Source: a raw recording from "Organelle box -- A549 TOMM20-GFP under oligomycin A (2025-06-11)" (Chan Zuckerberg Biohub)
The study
Live A549 human lung adenocarcinoma cells, endogenously GFP-tagged at TOMM20 (mitochondrial outer membrane), were given oligomycin A (0.5 or 5 µM), which blocks mitochondrial ATP synthase, or vehicle (DMSO), 3 h or 21 h before imaging. Each of the six conditions has one well with 9 fields.

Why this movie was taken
It is one field of well 06 (uninfected, 5 µM oligomycin A given 3 h before the first frame), part of a systematic collection comparing dose and treatment time; it was not chosen for what it shows. Top left: TOMM20-GFP. Top right: brightfield, one plane. Bottom left: nuclear stain. Bottom right: merge, GFP green and nuclear stain magenta. Spinning-disk confocal, 0.349 µm per pixel. There are only 3 frames, at 3, 4 and 5 h after treatment, so cells can move, divide or detach unseen between them. GFP is a maximum projection that may not span the full cell depth. Fluorescence is reduced in size, with gamma 0.7 and fixed contrast; the brightest parts can saturate. Bleaching, drift and focus are uncorrected. Fields of one well may overlap and are not independent replicates.

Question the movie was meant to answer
Do the mitochondrial marker, the nuclei or the overall appearance of the cells change between 3 and 5 h after 5 µM oligomycin A, and if so, how?

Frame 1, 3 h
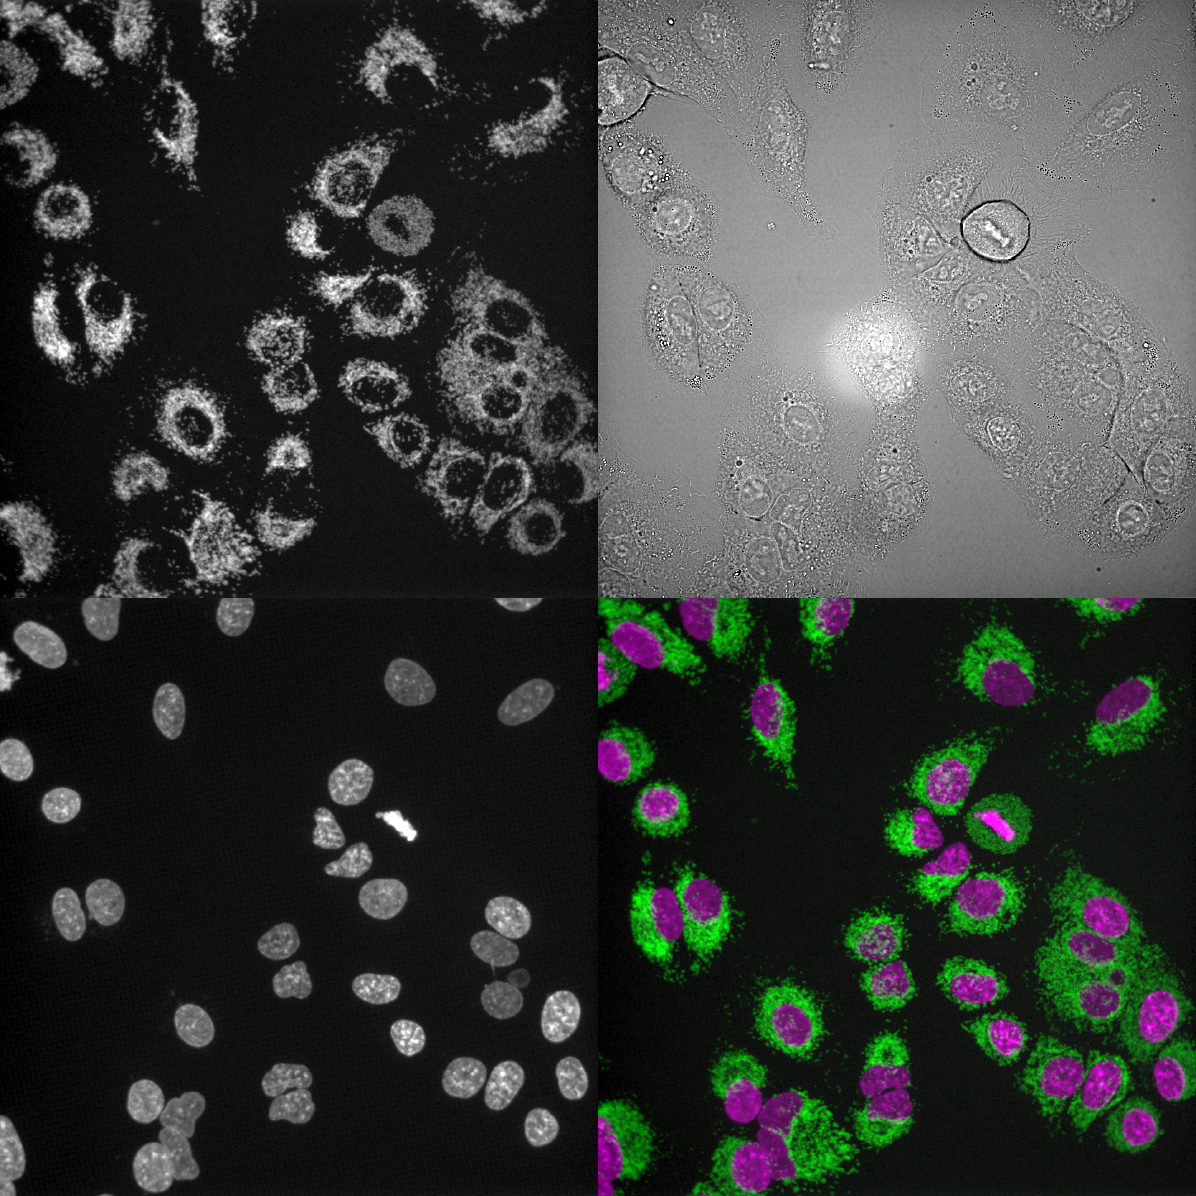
These A549 cells normally make ATP in two ways: by glycolysis in the cytosol, and in mitochondria, where respiration pumps protons out and ATP synthase lets them back in. Oligomycin A blocks the proton channel of that synthase; in human fibroblasts it leaves only leak respiration and raises membrane potential (PMC11089353), so glycolysis must take over the load. TOMM20, a receptor of the outer-membrane protein import machinery, reports where mitochondria are and roughly how much outer membrane they have, not their potential or ATP output.

Three hours into treatment, most cells remain spread and attached. Their interphase nuclei are intact, some oval and some lobed, with no widespread blebbing or chromatin collapse. Their mitochondria crowd around or to one side of the nucleus as short pieces and separate puncta, whereas vehicle cells at the same hour hold longer tubules. Fragmentation is therefore probably already under way and fits a blocked synthase, although one vehicle field is a thin comparison. One rounded cell holds its chromosomes in a metaphase plate, with a short arm of chromatin sticking out at one end and mitochondria dispersed through its cytoplasm, so at least this cell has entered mitosis; a second, at the field edge, has condensed chromosomes and is probably mitotic too. In the crowded group, a dim micronucleus about half as wide as its neighbours and a thin chromatin thread between two nuclei suggest an earlier faulty division, of unknown cause.

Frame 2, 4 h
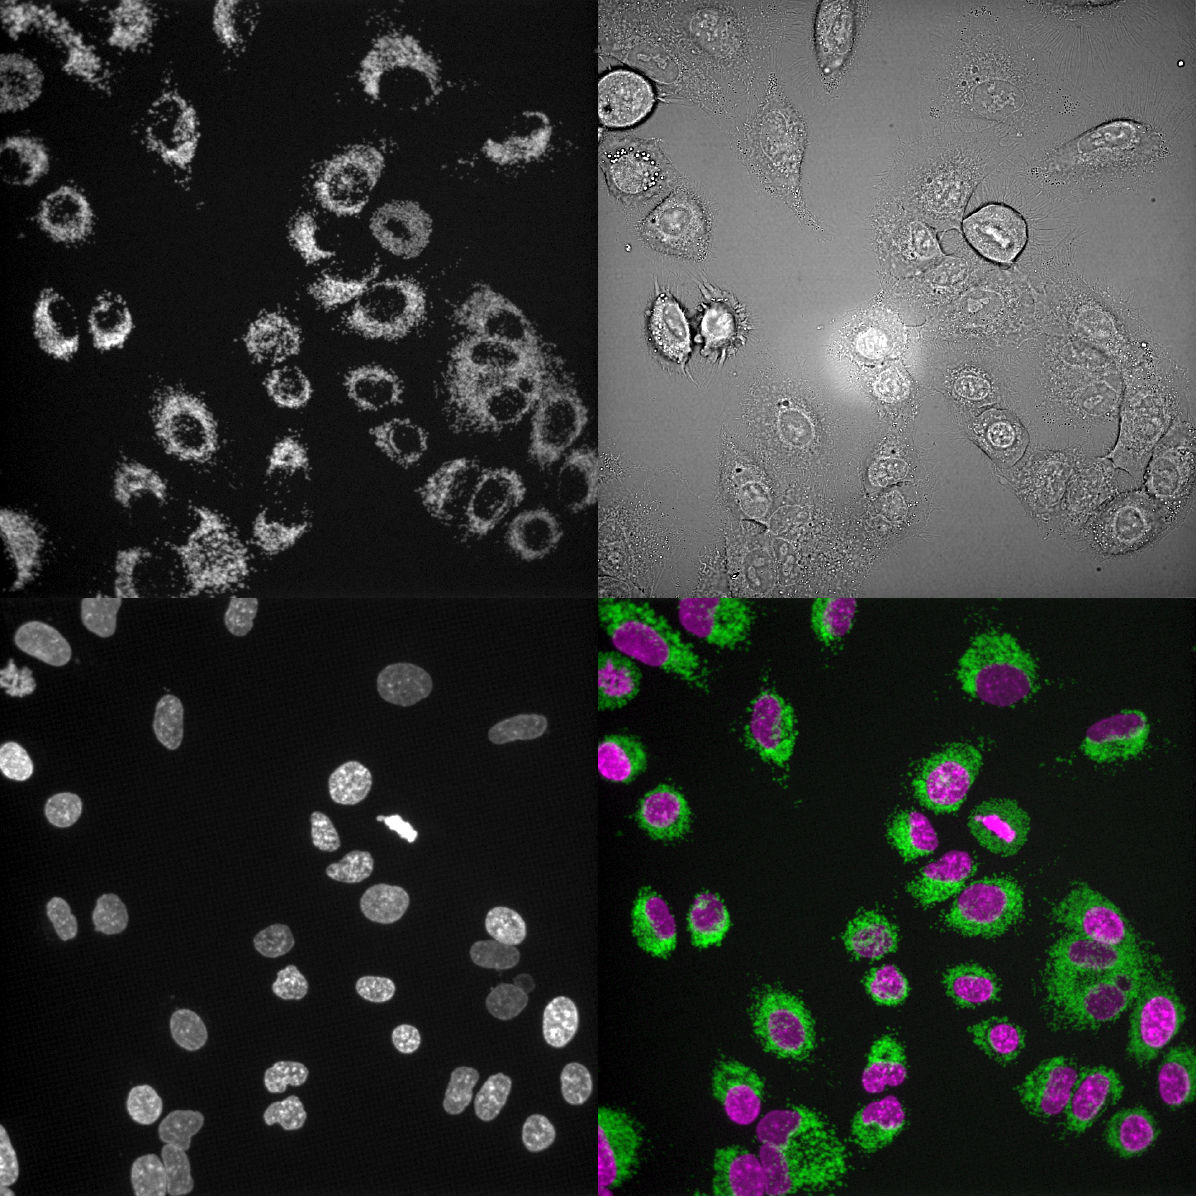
Several A549 cells are now pulling in their edges. The adjacent pair at the left, broad and flat at 3 h, has shrunk into two compact, separated bodies, both trailing fine fibres that are probably retraction fibres and one also fringed with spikes and small blebs; the elongated cell at the upper right has also drawn in. Mitochondria gather more tightly around nuclei and peripheral puncta thin out. The labelled area shrinks by about a fifth while brightness within it holds, so TOMM20 reports mainly redistribution with the cytoplasm; total signal also falls by about a fifth, but it falls at least as much in a vehicle field, so this is no evidence of outer-membrane loss. Weakened adhesion with continuing actomyosin tension could drive the contraction; energy stress is plausible, but phototoxicity or handling could do the same. Nuclei in the shrunken pair have lost roughly a fifth to a third of their area, and most others a little, but none is fragmented, so death is not established.

The metaphase cell still holds its plate an hour later, with the same arm of chromatin at one end. The edge cell, now better in view, shows separate condensed chromosomes not gathered into a plate, probably prometaphase, which confirms that it is mitotic. Untreated HeLa cells take about 35 to 40 min from nuclear envelope breakdown to anaphase (PMC4821802), so division is probably delayed, perhaps by unfinished chromosome attachment, low ATP or light damage.

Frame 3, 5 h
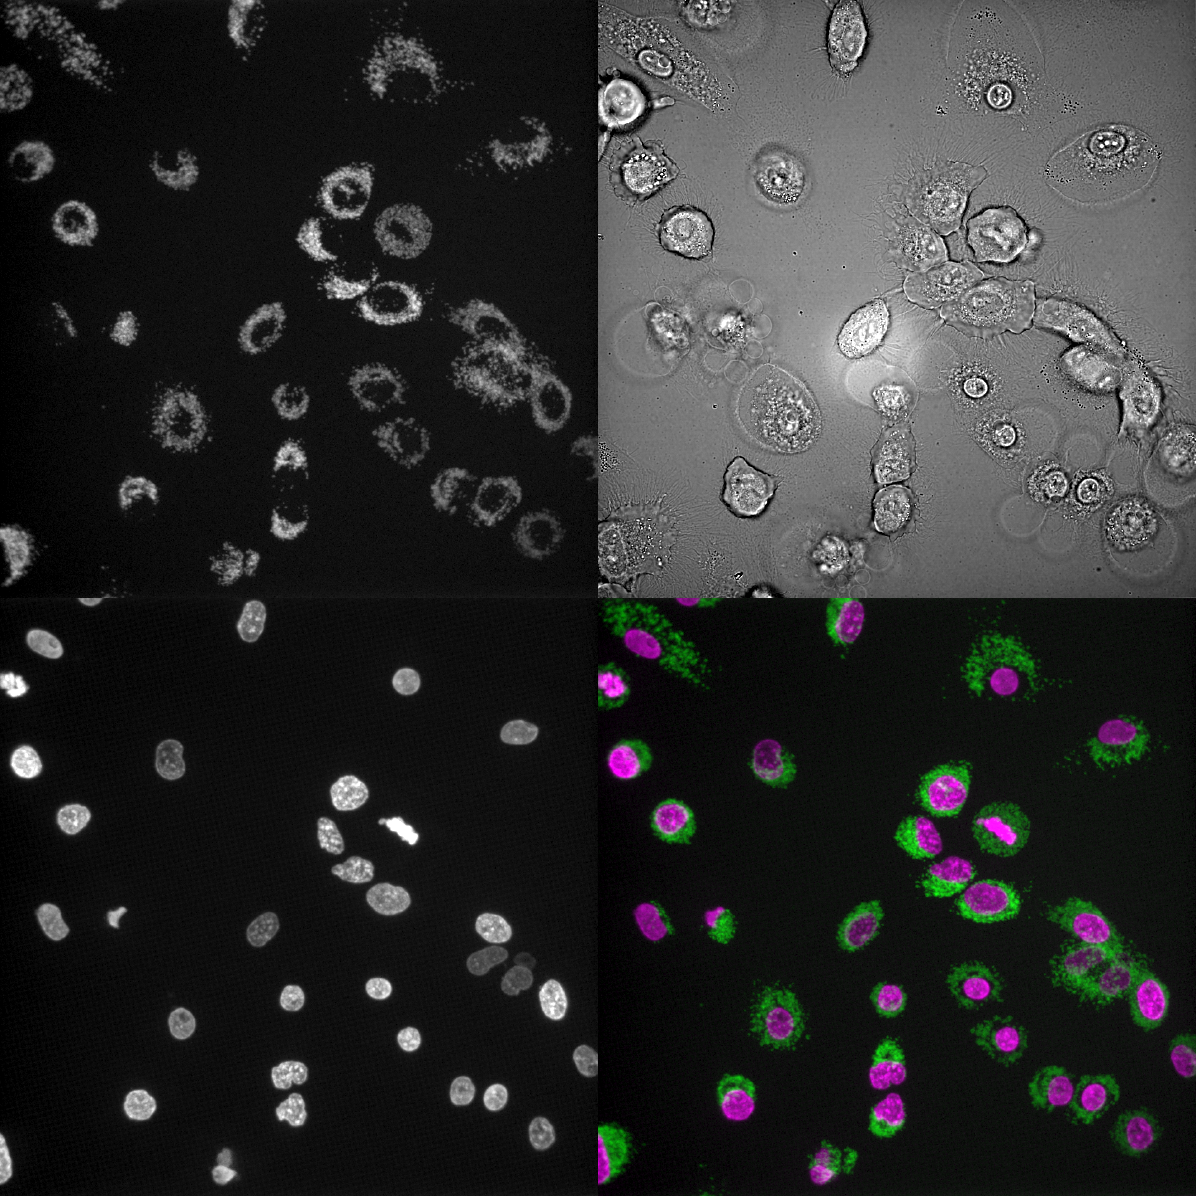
Cell injury is now widespread and takes two forms. Some cells have only contracted, keeping compact mitochondria, while many others, especially at the lower right, have raised large, clear membrane balloons around small, rounded, sharply outlined nuclei. That looks like oncotic, necrosis-like injury: when ATP runs short, water enters and pressure lifts membrane off a weakened cytoskeleton (PMC3513597). Nuclei shrink in both groups, to roughly 70% of their 3 h area in cells without balloons and 45% in ballooned ones, which suggests condensation alongside the swelling. The shrunken pair now carries balloons too; one nucleus has collapsed to a small dense remnant and the other cell has lost most of its TOMM20 signal, so both are probably dying. A ballooned cell at the lower edge holds a second dense, two-part nuclear remnant, and neighbouring nuclei there are gone, probably through detachment or movement.

Within labelled areas TOMM20 dims by about a third in ballooned cells but stays level in most others. Contraction concentrates it there, because total signal falls in both groups and as much in a vehicle field; bleaching probably contributes, with swelling, focus or outer-membrane loss adding to it in ballooned cells. The metaphase plate persists although its cell has begun to bleb, and the edge cell's chromosomes have clumped together without dividing, so both appear stalled in mitosis. Vehicle cells also contract, with spikes and small blebs, by this hour, so contraction cannot be credited to oligomycin. The large balloons, absent from that vehicle field but present in another field of this well, fit energy failure better, perhaps combined with light damage.

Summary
A549 cells draw ATP from glycolysis and from mitochondrial ATP synthase, which oligomycin blocks; ATP supports ion pumping, adhesion and cytoskeletal turnover. At 3 h most cells were spread and attached, with intact interphase nuclei and short, fragmented TOMM20-labelled mitochondria around the nucleus plus peripheral puncta. By 4 h a few cells had contracted, notably the left pair, and their mitochondria followed the shrinking cytoplasm inward. By 5 h injury was widespread but uneven. Many cells carried large, clear membrane balloons around small, round nuclei, while others were contracted without balloons, and a central group stayed attached. One nucleus of the left pair and one at the lower edge collapsed, and neighbouring nuclei at that edge were gone, through detachment or movement. A central metaphase plate was present in all three frames, and a second mitotic cell at the edge did not divide. Failing ion pumps, water entry and detachment of membrane from the cortex would explain the ballooning, but neither ATP nor membrane integrity was measured.

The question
The movie answers this partly. Cell appearance clearly changes: limited contraction between 3 and 4 h, then widespread contraction and ballooning between 4 and 5 h. Tracked nuclei shrink by 5 h to about 70% of their 3 h area in cells without balloons and 45% in ballooned ones, which also become rounder; two collapse. TOMM20 becomes more perinuclear in contracting cells and about a third dimmer within ballooned ones. Total TOMM20 signal roughly halves, but it does so in a vehicle field too, so no outer-membrane loss can be claimed.

Vehicle comparison narrows the cause. One vehicle field (3 h) also contracts, with spikes, small blebs and nuclei shrinking to about 78%, so imaging or handling alone injures cells. Large balloons appear in both 5 µM fields checked and not in that vehicle field. Mitochondria are already shorter at 3 h than in vehicle, whose longer tubules shorten later during imaging. Oligomycin, or oligomycin plus light, probably causes the early fragmentation and the ballooning; a few single fields cannot settle it.

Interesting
First, the left pair and the upper-right cell contract by 4 h and balloon by 5 h, whereas an upper cell with a very large balloon still looked flat at 4 h. Contraction may be one route to swelling rather than a required step; low confidence at hourly sampling. Imaging every few minutes with a membrane-impermeant dye and an ATP sensor would test this, beside unimaged oligomycin wells.

Second, in several ballooned cells TOMM20 stays near the nucleus while the balloons look largely empty of it. Mitochondria may remain held by the cytoskeleton as membrane lifts away; moderate confidence in the pattern, low in the cause. Membrane, actin and microtubule labels would test it.

Third, the metaphase plate lasts at least 2 h, with chromatin protruding from one end in all three frames, and the edge cell stays condensed as long. Unattached chromosomes, low ATP or light damage could delay anaphase; high confidence in persistence, low in cause. Kinetochore and checkpoint markers, checkpoint inhibition and vehicle mitotic timing would help.

